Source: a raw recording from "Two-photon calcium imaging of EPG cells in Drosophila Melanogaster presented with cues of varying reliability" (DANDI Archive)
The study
The authors image EPG neurons, the head-direction (compass) cells of the Drosophila central complex, while head-fixed flies walk on an air-supported ball with visual and/or wind cues. They ask how cue reliability shapes the head-direction signal, and how cues are combined and learned.

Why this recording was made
It is one of many, not chosen for what it shows. Adult female fly 63 (60D05/GCaMP7f) saw a bright stripe rotating in open loop, independent of its turns; stripe speed, direction and position are not in the file. Two-photon imaging of the protocerebral bridge, which runs across the frame; each half maps the full circle of directions. GCaMP7f brightens with calcium. Top: fluorescence, mean of 12 planes, so depth is lost. Bottom: rise above each pixel's 20th percentile in the clip, more smoothed; leftover brain movement also shows there. 138 frames, 0 to 29.88 s, about 0.22 s apart, each averaging two volumes. Rigid in-plane motion correction, no bleaching correction; fixed contrast; scale not recorded; view rotated, possibly mirrored. Ball record: almost no turning until about 8 s, then mostly turning in the negative direction, with reversals, to -481 degrees at 27 s.

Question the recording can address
Where is EPG activity in the bridge, and how does it change over time, while the stripe rotates and the fly turns or does not turn?

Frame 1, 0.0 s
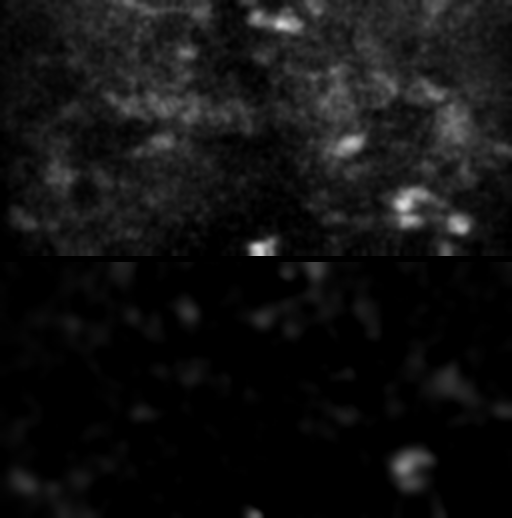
EPG neurons are the fly's compass cells. Each takes input in one wedge of the ellipsoid body and sends an axon to a glomerulus of the protocerebral bridge, so the ellipsoid body's single bump of activity is copied once into each half of the bridge. Other work shows that local excitation and broad inhibition sustain the bump, turning signals shift it, and visual inputs from ring neurons anchor it to landmarks. Here the stripe rotates regardless of the fly's turns, so vision and self-motion can disagree. The question is whether the bump follows the stripe, the fly's turning, both or neither.

At the start the fly is barely turning, and the compass shows only weak, patchy activity. The two arms of the bridge probably correspond to the dim, granular bands on either side of the dark midline. GCaMP7f is modestly above baseline in the outer part of one arm, with a fainter rise toward the inner part of the other. That spacing would suit paired bumps, but one frame cannot establish them. The strongest rise is in a compact, curved structure below the outer arm. Its shape suggests a cell body or neurite outside the glomeruli, and slight brain movement could also produce the rise, so I would not read it as heading.

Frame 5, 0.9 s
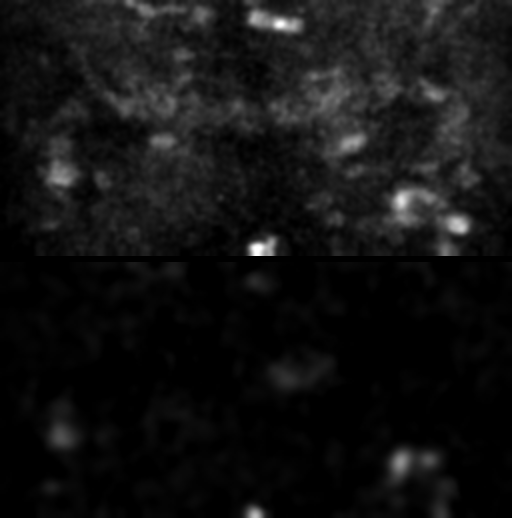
The compass now seems to hold a weak pair of activity bumps, and the pair changes position although the fly is hardly turning. GCaMP7f first rises in the middle of one arm of the bridge and the outer part of the other, then dims at both sites by about 0.4 s. By 0.7 to 0.9 s, it has risen at the outer end of the first arm and near the midline in the second. One side shifts outward and the other inward, roughly in step, as expected if both halves copy one ellipsoid-body bump. This strengthens the earlier tentative pairing.

Self-motion probably did not drive the shift. The rotating stripe could have pulled the bump, or a weakly anchored network could have drifted or jumped. Activity is too faint midway to tell smooth travel from a jump, or to settle direction on a circular map. The curved structure below stays bright throughout, so it still looks separate from the heading signal.

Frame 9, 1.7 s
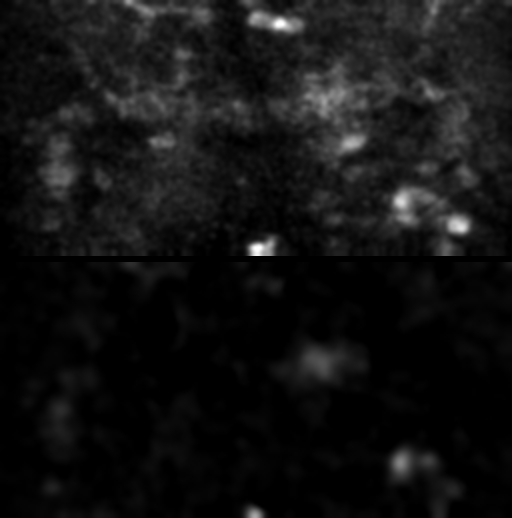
The compass bump now travels gradually through the bridge while the fly is still hardly turning. In one half, GCaMP7f activity leaves the midline glomeruli and moves outward, brightening as it goes. In the other, activity at the outer tip spreads inward along the arm and dims. Both patches therefore move the same way along the bridge, as expected when the two halves copy one rotating ellipsoid-body bump. The steps are small from moment to moment, which argues against a jump here.

With little self-motion signal, the rotating stripe is the likely driver through ring-neuron input, though spontaneous drift remains possible without the stripe's position. This direction also offers another reading of the earlier change: the bump may have passed the end of each half's map and reappeared at the other end, making one continuous rotation. The unequal brightness of the two copies is unexplained. The curved structure barely changes, which further separates it from the moving bump.

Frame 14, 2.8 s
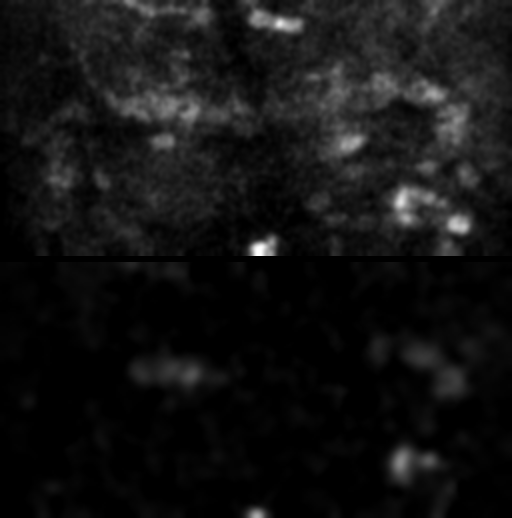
The compass bump advances again while the fly is hardly turning, but this time in a quick step followed by a near-pause. By 2.0 s both copies have faded, leaving only a trace in the inner glomeruli of one half. By 2.2 s GCaMP7f has risen in the outer arm of that half and the inner-to-middle arm of the other, the same direction along the bridge as before. Activity peaks around 2.4 to 2.6 s, then dims at 2.8 s as its weight creeps onward, toward the outer tip on one side and the midline on the other.

The matched shift strengthens the two-copy reading. The dim moment could be a fast sweep blurred by averaging, or one bump collapsing as another forms farther along. Stripe input through ring neurons remains the likely driver, but uneven progress suggests that the network may resist and then catch up, or drift by itself. The patchy outer activity probably reflects neighbouring glomeruli.

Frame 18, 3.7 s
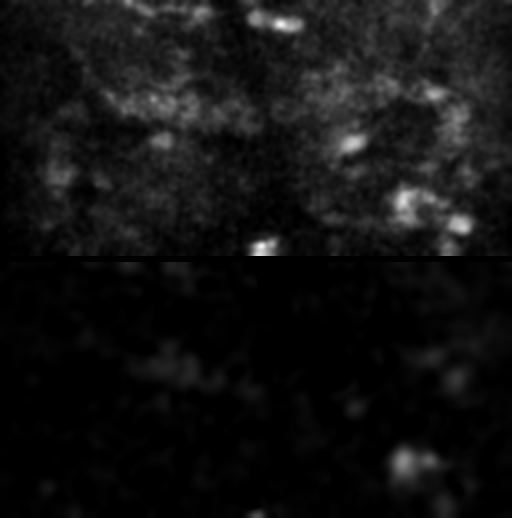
The compass bump lingers, then weakens with little movement. GCaMP7f stays raised in the same two places until 3.3 s, the outer arm of one half and the inner-to-middle arm of the other, and is slightly stronger around 3.1 s. Both copies then dim together, leaving faint traces by 3.7 s. The remaining signal lies nearer the outer tip on one side and spreads thinly toward the midline on the other, a hint of continued travel in the earlier direction.

The shared fade suggests that EPG firing fell across the bump. Because calcium and the indicator decay slowly, firing probably dropped before the signal did. The curved structure stays bright, which argues against a general loss of focus. The bump creeps here after a quick step, so it may lag and then catch up with a stripe that moves steadily, although the stripe's motion is unknown. With the fly hardly turning, weak self-motion drive may also leave the bump poorly sustained.

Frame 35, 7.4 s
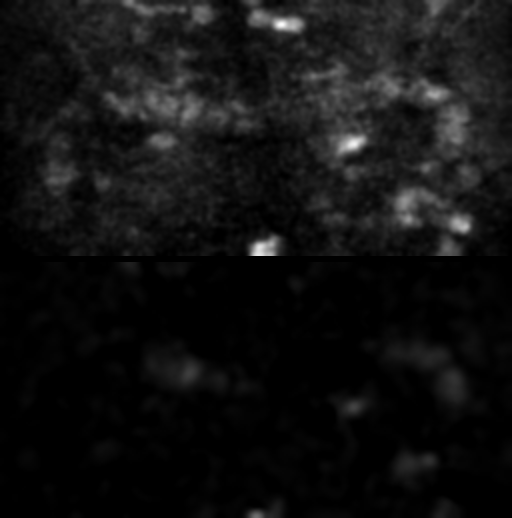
The compass bump completes a second circuit of its map while the fly still hardly turns. GCaMP7f in the bridge is almost gone by 4.4 s. By 4.8 to 5.0 s, paired activity returns near the midline in one half and at the outer tip of the other. The inner copy edges outward by 5.7 s, then both copies step forward within about 0.2 s; from 5.9 s activity occupies the outer arm on that side and the inner-to-middle arm on the other. Both copies then creep onward slowly and dim by 7.4 s.

This repeats the earlier sequence in the same direction 3.7 s later, including the quick step, so regular stripe rotation now looks likelier than spontaneous drift. The recurring fade and slow phase could reflect uneven visual drive around the circle, or network inertia. The curved structure dims gradually across the circuit, and a compact spot beneath the inner arm stays raised after the bump passes, so neither tracks heading.

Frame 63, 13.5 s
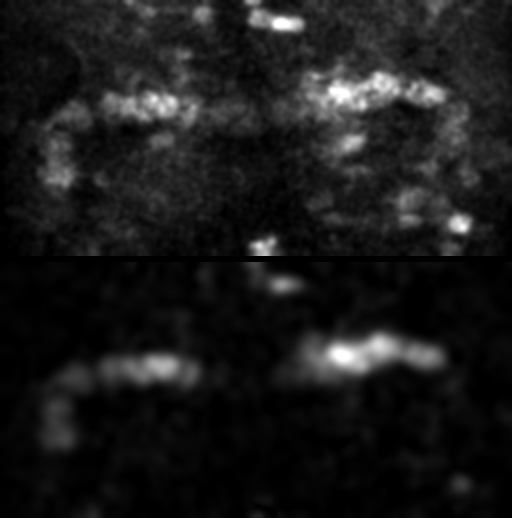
The compass bump strengthens abruptly as the fly begins to turn. The second circuit fades almost to nothing by 8.1 s, and a pair as weak as before returns near one midline and the opposite outer tip from 8.3 s. Then, between 9.2 and 9.4 s, the summed GCaMP7f rise in the bridge triples, and by 10 s the middle-arm copy is about four times as strong as a lap earlier. The curved structure barely changes at that moment, so the gain belongs to the EPG network rather than to focus. The ball had turned only about 5 degrees by 9 s and 46 by 10 s, so the gain comes with the start of turning. In walking flies, EPG peaks rise only modestly with turning speed (PMC5440168), so a change in walking or arousal state probably contributes.

The bump's travel hardly changes. It completes another circuit between 9.8 and 13.5 s in the same direction, roughly 100 degrees per second, whereas the fly's net turning from 9 to 13 s averages about 27, so the stripe probably still sets the travel. By 11.3 s the weight has crept to one outer tip and the opposite midline. At 11.8 s dim activity spans most of the bridge, so the old bump's decaying calcium probably overlaps the new one.

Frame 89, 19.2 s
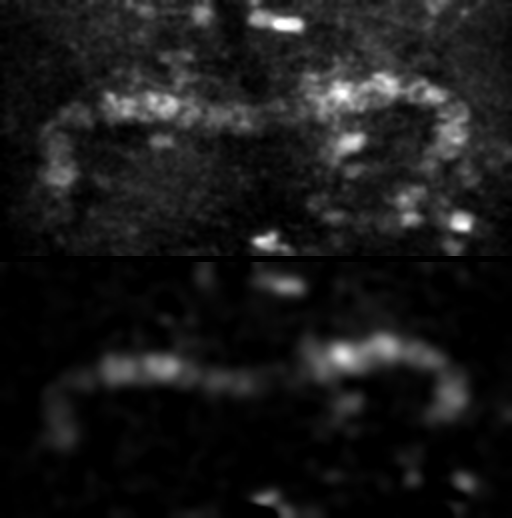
The compass keeps the lap's regular rhythm with a strong bump, but it now seems to step back across one part of the circle instead of going round. From 15.1 to 15.7 s, GCaMP7f activity drains from the outer arm of one half through its middle toward the midline, while in the other half it leaves the inner arm for the outer tip. Both shifts run opposite to the usual direction. Activity strengthens in that inner arm and outer tip until 16.8 s, then steps quickly in the usual direction to the middle arms by 17.4 to 17.9 s. Both copies stay strong to 18.3 s, and by 19.2 s a similar but less clear retreat has begun.

The bump therefore shuttles between two sites about half a circle apart, where a moving stripe could pull it either way. Steady negative turning might have pushed it back, but comparable turning before 11.8 s did not. The spread state returns at 15.5 and 19.2 s, 3.7 s apart; fly turning with reversals would hardly keep such time, which favours visual drive. A bright spot beyond the bridge, near the midline, brightens with the inner arm each lap, so it is probably an EPG cell body or neurite sharing that heading.

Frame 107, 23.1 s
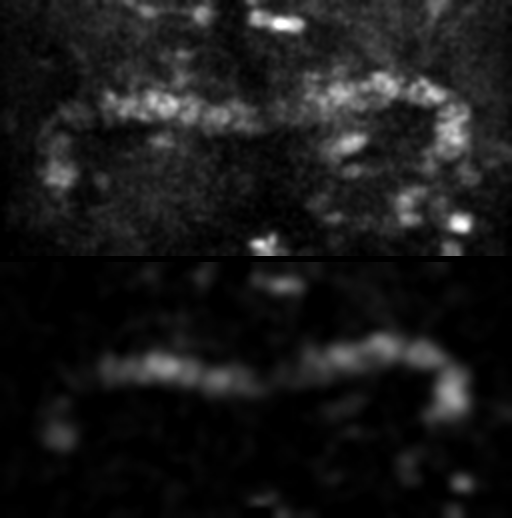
The compass goes round once more in the usual direction, with two strong resting places linked by quick transfers. GCaMP7f settles in the outer tip of one half and the inner arm of the other from 19.8 to 20.5 s, strengthening there. By 21.2 s the tip is dimming while the middle arm of the same half has risen. Both copies are strongest around 21.8 s, then creep onward by 22.5 s.

At 23.1 s activity is again dim and broad, 3.9 s after the last such state, so the stripe-like rhythm holds. It now weighs toward the midline in one half and the outer tip in the other, which fits onward travel around the circle better than a step back. Activity is also spread at 21.2 s, when individual glomeruli are brighter. Summed over the bridge, the signal declines smoothly into the next resting place rather than dipping at 23.1 s, so the faint, broad look probably reflects transfer and slow calcium decay more than a separate loss of EPG drive.

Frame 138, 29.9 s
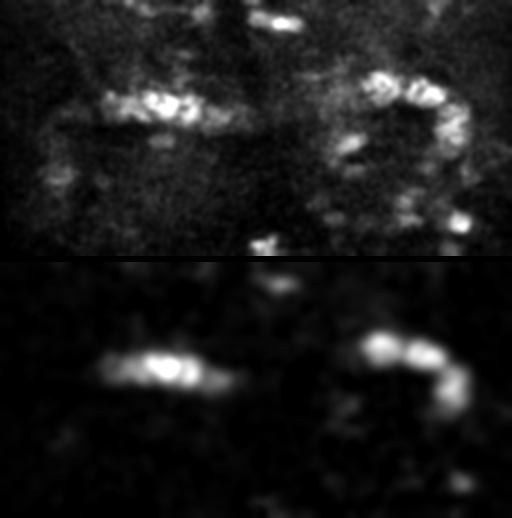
The EPG compass goes round nearly twice more, returning by 29.9 s almost to its 26.2 s pattern. From 23.8 s GCaMP7f again rests in one outer tip and the opposite inner arm, and it transfers to the middle arms near 24.9 s. Paired activity dims and spreads by 27.0 s, weighted toward the other outer tip and the midline as expected for onward travel, then reforms at the first two sites. It strengthens there through 27.9 s, starts to shift at 28.6 s, and by 29.0 s has moved to the middle arms; both copies then creep onward. The dim stage again falls between the same two resting places, which suggests a rapid crossing at one part of the circle.

The two transfers are about 3.8 s apart, close to the pace before the fly began turning. Vision therefore probably still dominates the bump's position. This stretch tests that only weakly, because net turning averages about 12 degrees per second from 23 to 27 s, with a reversal, and the ball record then ends. Self-motion could still cause brief deviations, and without the stripe's position its control remains inferred.

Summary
EPG neurons encode heading as one bump of activity around the ellipsoid body, and their axons copy it into both halves of the bridge. Other work shows that recurrent excitation and inhibition sustain this bump, while visual and self-motion inputs move it. Here the two copies are weak until about 9.2 s, while the fly hardly turns, yet they travel in step the same way along the bridge (1.7 and 7.4 s). Between 9.2 and 9.4 s, as turning begins, GCaMP7f signals jump and stay strong on each later circuit. The rhythm barely changes: activity enters the same middle-arm site near 2.2, 5.9, 9.7, 13.4, 17.3, 21.0, 24.8 and 28.6 s. The network thus keeps a lap of about 3.7 to 4.0 s while its amplitude rises. Each lap is uneven, with two resting places and quick transfers. One transfer looks broad and dim; near 15.5 s, and less clearly at 19.2 s, it seems to run backward. The rotating stripe probably sets the position, and a change in movement or state probably raises the gain.

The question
The movie answers this partly. Where and when are clear: paired EPG activity cycles through both halves, mostly in one direction, and the kymograph shows the same site recurring about every 3.8 s before and after turning starts. Frames at 1.7, 7.4, 19.2 and 29.9 s show successive map positions and the gain in strength. What drives the bump is less certain. Near-constant laps despite irregular turning favour the stripe over self-motion, and rotation without turning rules out turning as the sole cause. A fixed internal rhythm is unlikely, because in another open-loop recording of this fly the laps last 1.9 s, and in other flies about 3.9 s or 5.7 to 6 s. Without stripe position, visual control remains inferred, and small self-motion contributions cannot be measured.

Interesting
1. Bump strength rises about fourfold between the circuits at 5.9 and 9.7 s without a matching change in pace. The network may control gain separately from position. The fly's other recording also strengthens as turning starts, near 2 s, and in another fly the bump keeps circling but weakens during a long stretch without turning. The rise is certain; the cause is not, since walking, arousal or visual attention could contribute. Test with forward speed, repeated walking bouts and silencing of modulatory neurons.

2. The bump lingers at two places about half a circle apart, and the middle-arm site switches on sharply and stays bright for about half of each lap. Between them it can go onward (11.8, 23.1 and 27.0 s) or apparently back (15.5 s, perhaps 19.2 s). Visual input may be uneven around the circle, or the network may resist and then jump, with turning perhaps tipping the route. The resting places are robust; the backward steps are less so, because calcium decay blurs them and five crossings are few. Test by varying stripe speed, direction and starting position with faster imaging.

3. Two structures outside the bridge behave differently. A bright spot near the midline brightens once per lap with the neighbouring inner arm, here and at the faster pace of the fly's other recording, so it is probably an EPG cell body or neurite tuned to heading; confidence is moderate. The curved structure below one outer arm is bright early and fades before the bump strengthens, without clearly following its cycle. It could carry state-related activity, but slow brain movement is equally plausible, so confidence is low. Test with separate planes and a calcium-insensitive co-label.

